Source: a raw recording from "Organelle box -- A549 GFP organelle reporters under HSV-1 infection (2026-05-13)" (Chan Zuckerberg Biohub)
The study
Live human lung adenocarcinoma cells (A549), each well carrying one GFP organelle marker, were left uninfected or given mCherry-tagged herpes simplex virus 1 at MOI 3 and imaged on a spinning-disk confocal. For this marker there are 9 uninfected fields (well D3) and 15 infected fields (well C3).

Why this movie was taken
It is one uninfected control field, for comparison with infected fields; it was not chosen for what it shows and may be uneventful. Four panels show the same field: top left, GFP-tagged COG8, a Golgi marker (maximum projection, perhaps not the cells' whole depth); top right, label-free phase reconstructed from brightfield, one plane; bottom left, the virus's mCherry channel, one plane, with no virus added here; bottom right, Hoechst (DNA), one plane. There are 8 frames, 3 h apart, from 0 to 21 h after virus was added to the infected wells; 0.352 µm per pixel. Cells can move, divide or detach unseen between frames. Fluorescence is shown with gamma 0.7 and fixed contrast; the brightest parts can saturate. Bleaching, drift and focus are uncorrected. Fields of one well may overlap and are not independent replicates.

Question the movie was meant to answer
Without infection, do the COG8-marked Golgi, the cells and their nuclei change over 21 h of imaging, and if so, how?

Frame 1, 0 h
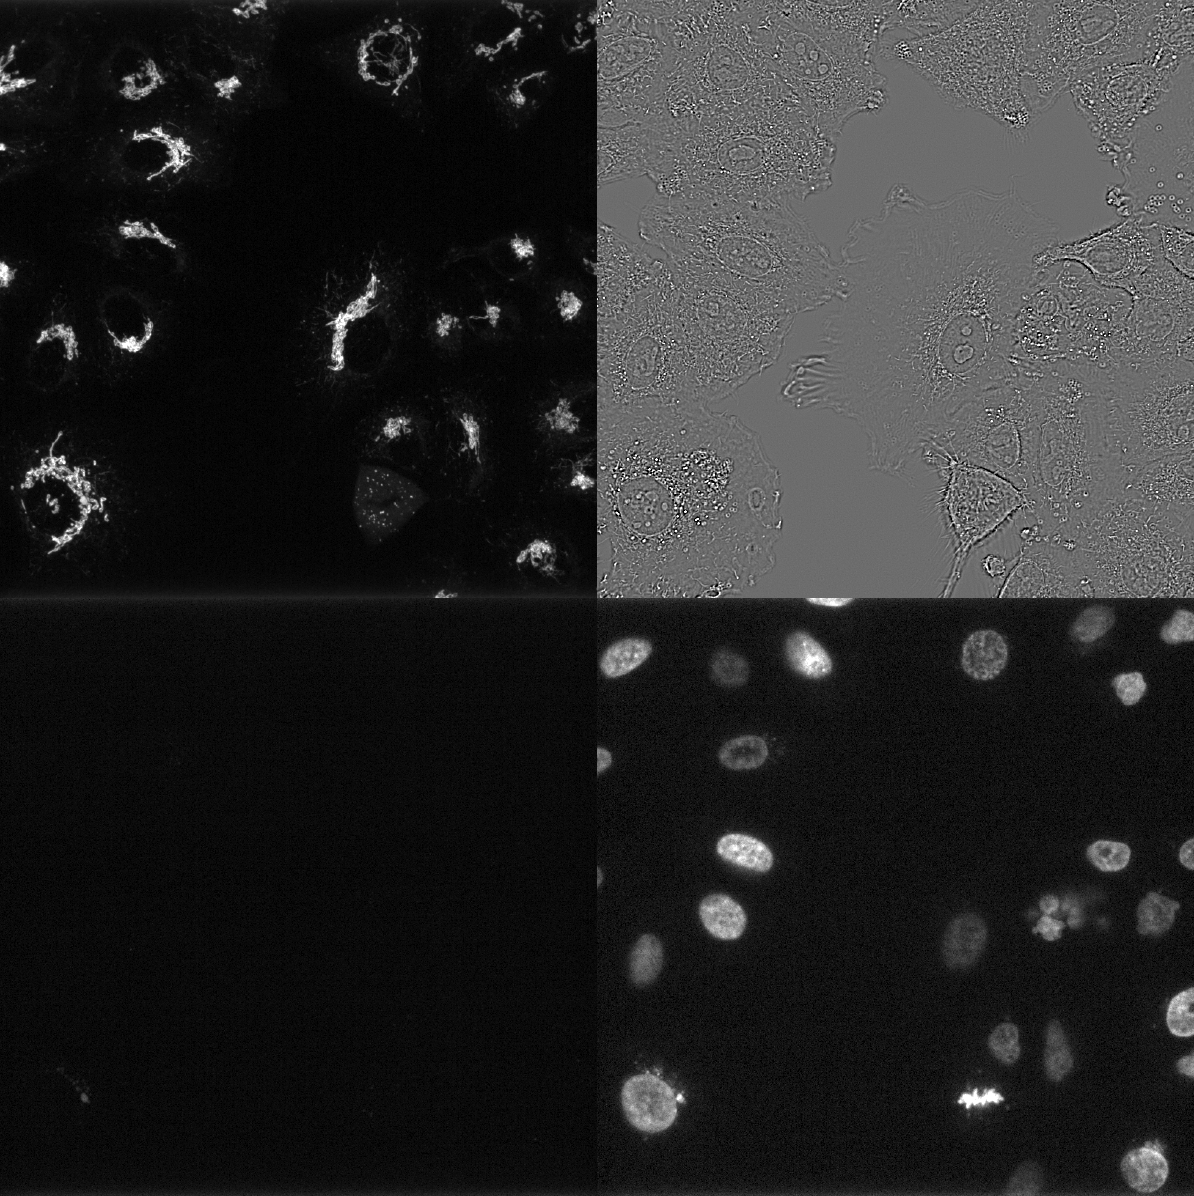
These A549 cells carry GFP on COG8, a subunit of the COG complex, which in other work tethers vesicles recycling enzymes back between Golgi cisternae. In interphase, microtubules and dynein normally gather Golgi stacks into a ribbon beside the nucleus; at mitosis the ribbon breaks up so that both daughters inherit it. HSV-1 can also disperse the Golgi, so this uninfected field must show how much change comes from division, migration, death or imaging alone.

At 0 h most cells hold a compact juxtanuclear ribbon, some curving around the nucleus as crescents or near-rings. One cell is in metaphase: its chromosomes form a dense, ragged plate, and its COG8 has become scattered puncta over a diffuse cytoplasmic haze, so Golgi dispersal here needs no virus. The monolayer is subconfluent, and a broadly spread cell extends a thin lamella into the gap, its long ribbon on the nuclear side facing open space, perhaps polarised for migration.

The cells are heterogeneous. One has its DNA split into several small lobes, from either faulty mitosis or apoptosis; a giant, granule-filled cell has an enlarged nucleus. Its faint mCherry-channel speck coincides with a Hoechst-channel spot, so is probably autofluorescence.

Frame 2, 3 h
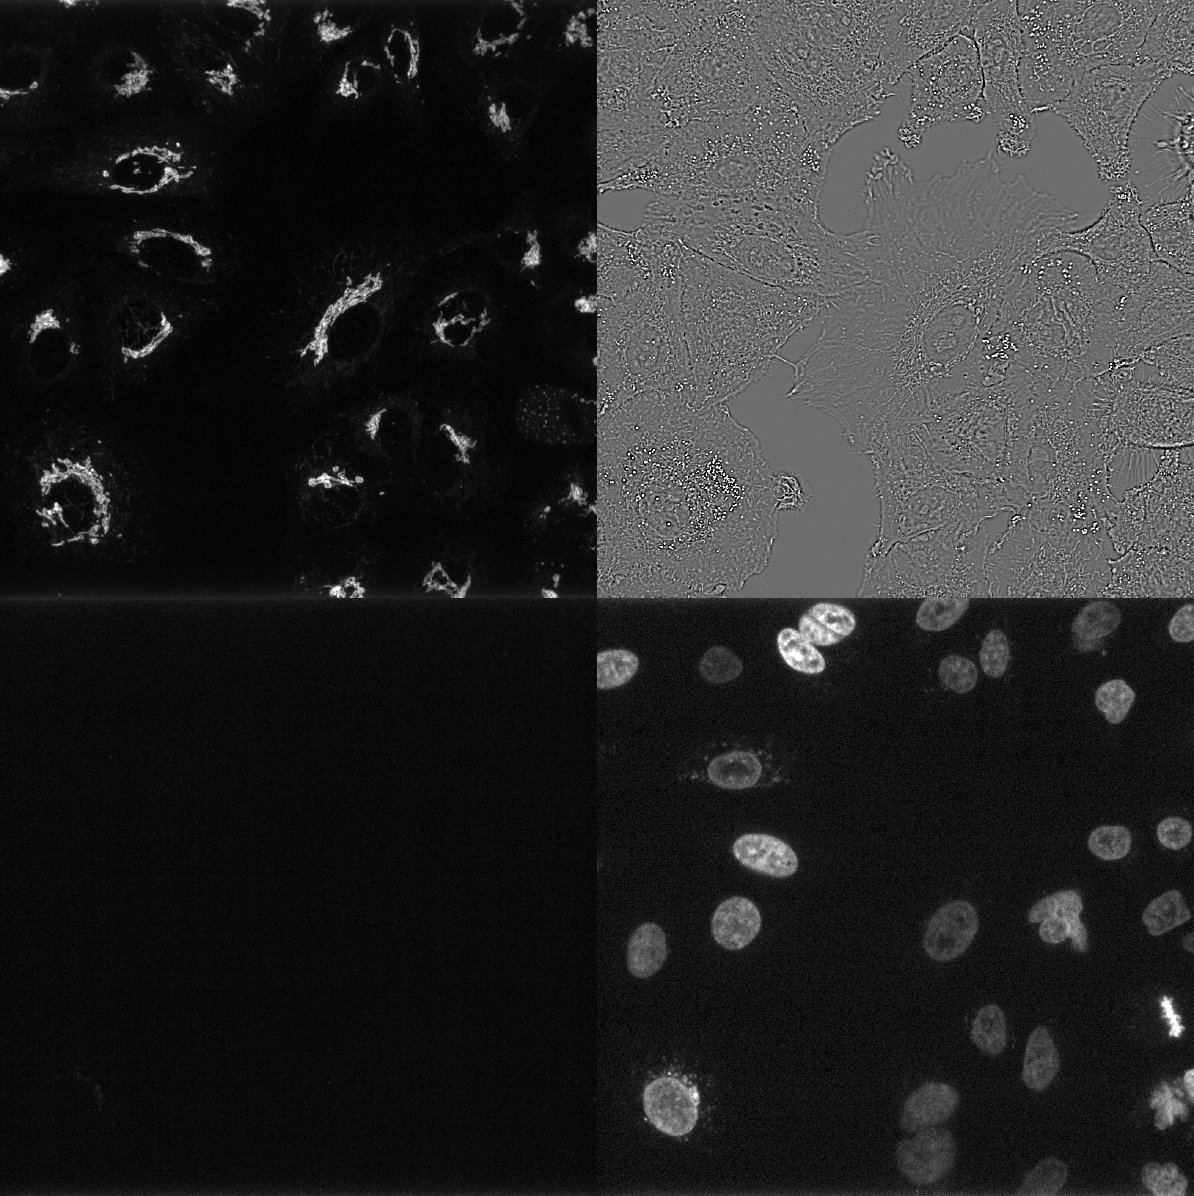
The population is cycling, and Golgi dispersal is reversing within 3 h. Where the metaphase cell stood, there are now two touching interphase nuclei, probably its daughters, with COG8 regathered on their far sides. One cluster still looks like coarse blobs and small rings, probably a ribbon not yet fully relinked. The cell with a Golgi ring around a round, grainy nucleus has also become two smaller neighbours, each with its own compact Golgi, so it was probably nearing mitosis at 0 h. Another cell is now in metaphase, its COG8 again in fine puncta over haze.

The cell with split DNA has survived: its lobes are larger and closer together, and its two small Golgi clumps have become a perinuclear web. That favours faulty mitosis over apoptosis.

The spread cell's lamella has advanced and met neighbours across the gap, its ribbon still on the same side of the nucleus. Its polarity has therefore persisted.

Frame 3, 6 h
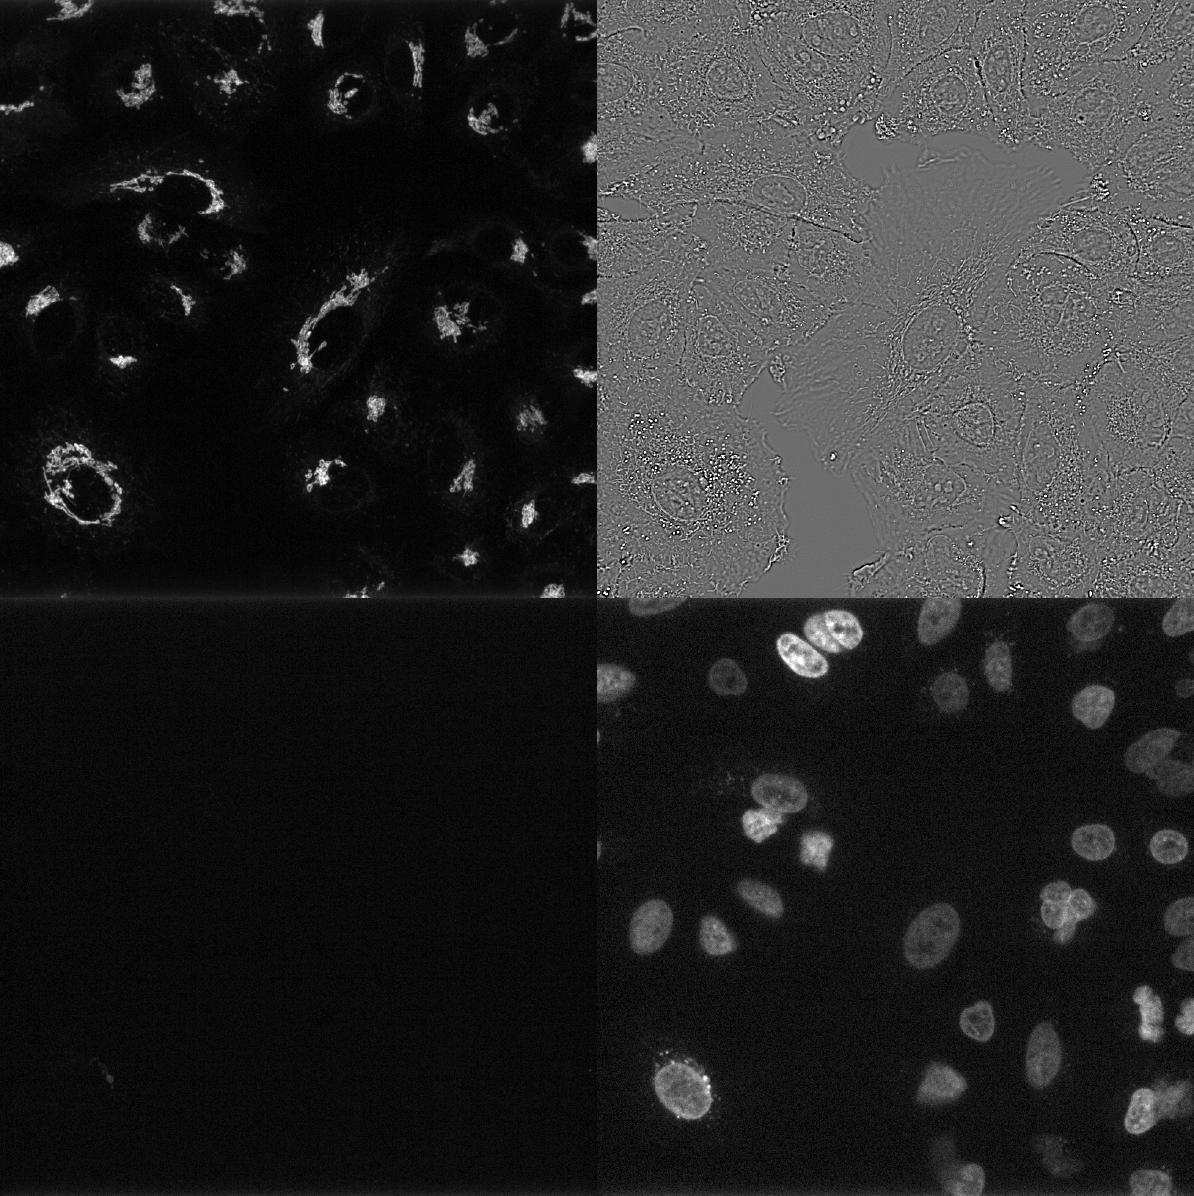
Three divisions have finished within this interval, each leaving cells with a gathered Golgi. The cell in metaphase at 3 h has probably become a pair of small nuclei, one elongated and lobed, and its scattered COG8 puncta have given way to a compact cluster beside that nucleus. Two interphase neighbours, one with a bright oval nucleus and one with a round nucleus, have each been replaced by two smaller nuclei, so their mitoses fell unseen between frames. The first pair is denser and more angular, which suggests more recent mitotic exit with chromatin still decondensing. Its COG8 is already regrouped too, so fragmentation and recovery can fit inside 3 h.

The multilobed nucleus now shows distinct rounded lobes, and its Golgi web has drawn into one irregular clump, further supporting survival after faulty mitosis.

The spread cell keeps its long, one-sided ribbon as its lamella narrows the gap. Another cell's nucleus has shifted, and its Golgi ring has been drawn into a trailing ribbon, probably by migration.

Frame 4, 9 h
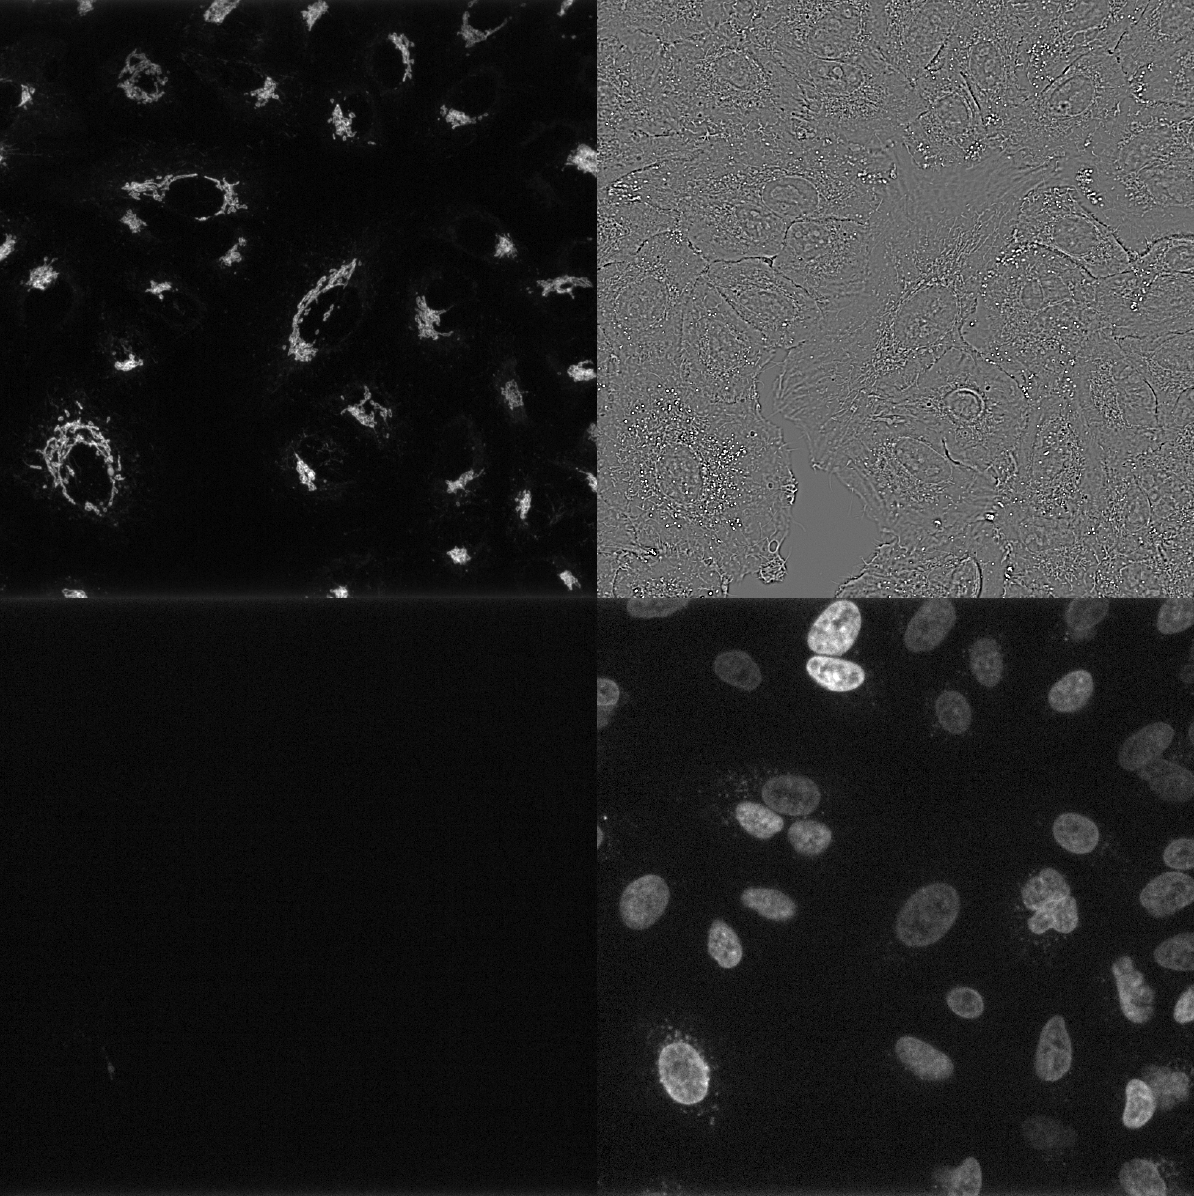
No cell is visibly in mitosis at 9 h, and the daughters of the recent divisions are settling into interphase. The dense, angular pair has become two smooth ovals with distinct chromatin foci, supporting recent mitotic exit at 6 h, and each daughter keeps a compact Golgi. The multilobed nucleus has enlarged into fewer, broader lobes pressed together, and its Golgi lies as a crescent along one side, so the cell is still surviving its probable faulty mitosis.

Interphase Golgi are also remodelling. One clump has opened into a ring over its nucleus, while the open arc in one of the cells born by 3 h has condensed into a clump. The ribbon drawn out by the shifting nucleus at 6 h has not collapsed: it still arches around that nucleus as a partial ring, with its trailing mass beside it. The giant cell's ring, joined up at 6 h, has loosened again into strands and short fragments, much as at 0 h, without mitosis or mCherry gain; ribbon relinking and unlinking may contribute, but neither is shown.

The spread cell and its neighbours have closed the gap above its nucleus, leaving only a smaller one below. Its ribbon still holds its side despite the new contacts.

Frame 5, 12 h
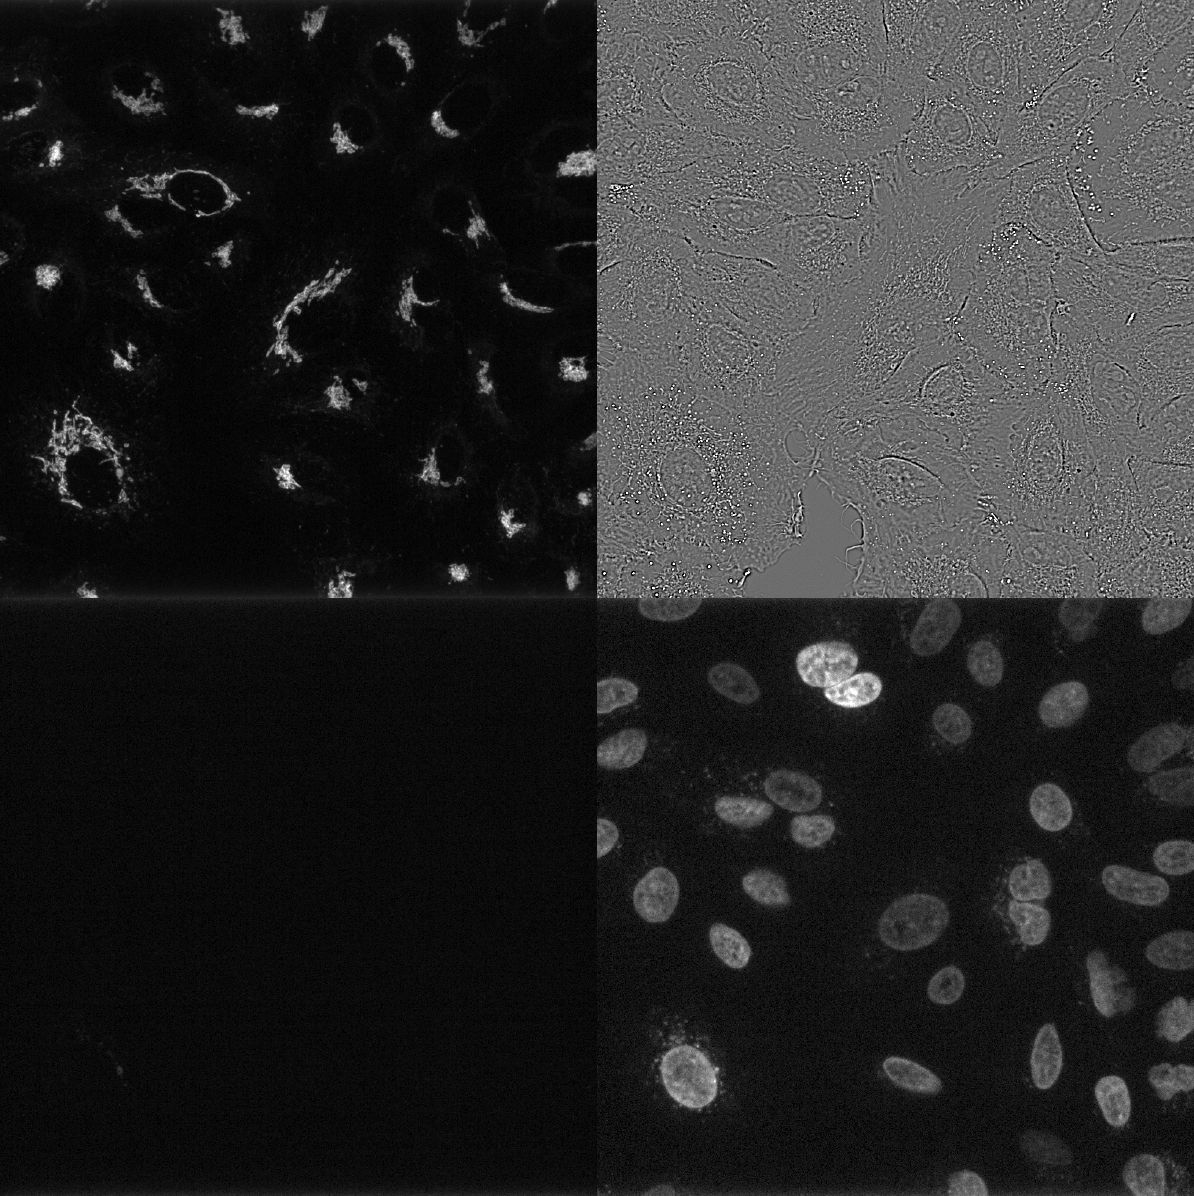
No new mitosis is visible at 12 h, so the Golgi reshaping in this interval is happening in interphase. It runs both ways: the ring that opened by 9 h has gathered to one side of its nucleus, while the partial arc around a neighbouring nucleus has closed into an almost complete ring. Microtubule-based transport and ribbon fusion and severing probably drive this, though neither is shown.

The cell with the multilobed nucleus now has two main rounded lobes pressed together. Its Golgi crescent sends a prong into the cleft between them, so the Golgi seems to fit itself to the nuclear shape. The lobes may have merged, or some may lie out of plane.

The spread cell's nucleus has turned, yet its Golgi remains a long ribbon on the same side. Around it, the gap has shrunk to a small space below, so cells are still spreading toward confluence. The giant cell's Golgi stays stranded but is no more dispersed, and mCherry shows no gain, arguing against progressive damage.

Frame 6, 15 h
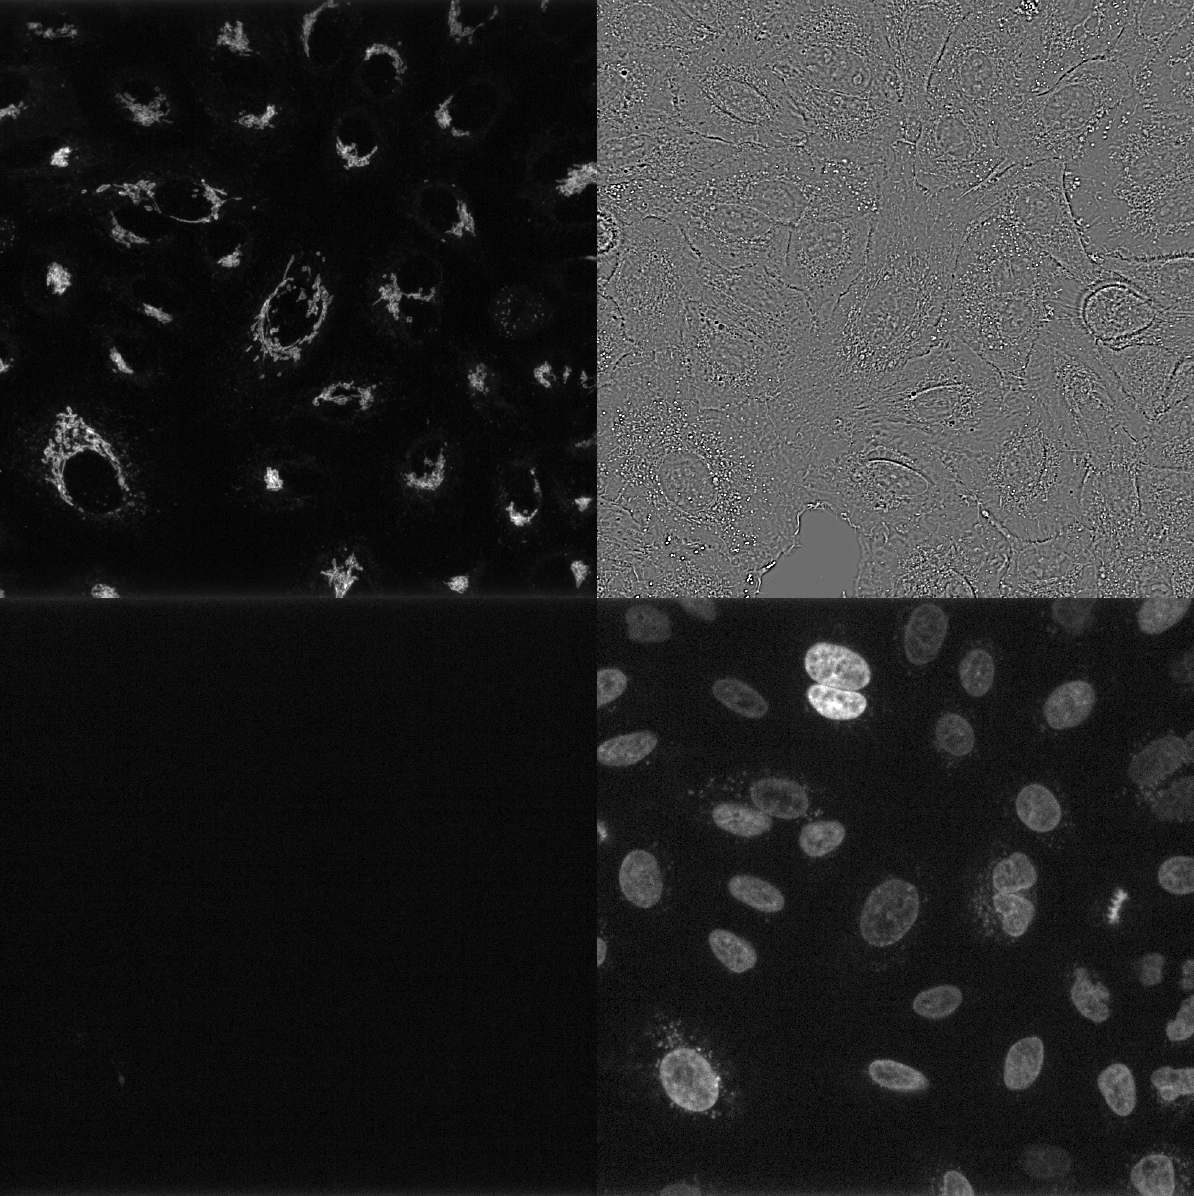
Mitosis has resumed. The cell with the elongated nucleus and crescent ribbon at 12 h is now rounded and in metaphase, with a narrow, ragged chromosome plate. Its COG8 has become dim, fine puncta over haze, so full ribbon breakup fits within 3 h. Mitotic kinases, known from other work to unlink and vesiculate Golgi stacks, probably drive this. Just below it, one nucleus has been replaced by two small ones with several compact COG8 clusters between and beside them, probably a division completed between frames. A rounded cell cut off at the opposite edge is probably mitotic too.

The spread cell has lost its one-sided ribbon: COG8 strands and separate pieces now encircle its intact nucleus. That nucleus has grown by about a quarter since 3 h, to roughly 400 µm², as expected of a cell nearing division, so this may be the G2 unlinking that precedes mitosis in other cells (PMC9263219). Loss of free edge explains it less well, because most contacts had formed by 9 h with the ribbon unmoved and the remaining gap has barely shrunk since 12 h; stress is also possible. Nearby, the near-complete ring has opened again, while the giant cell's strands have gathered above its nucleus. The two-lobed nucleus keeps its Golgi prong in the cleft. Without mCherry gain, this remodelling is part of the uninfected baseline.

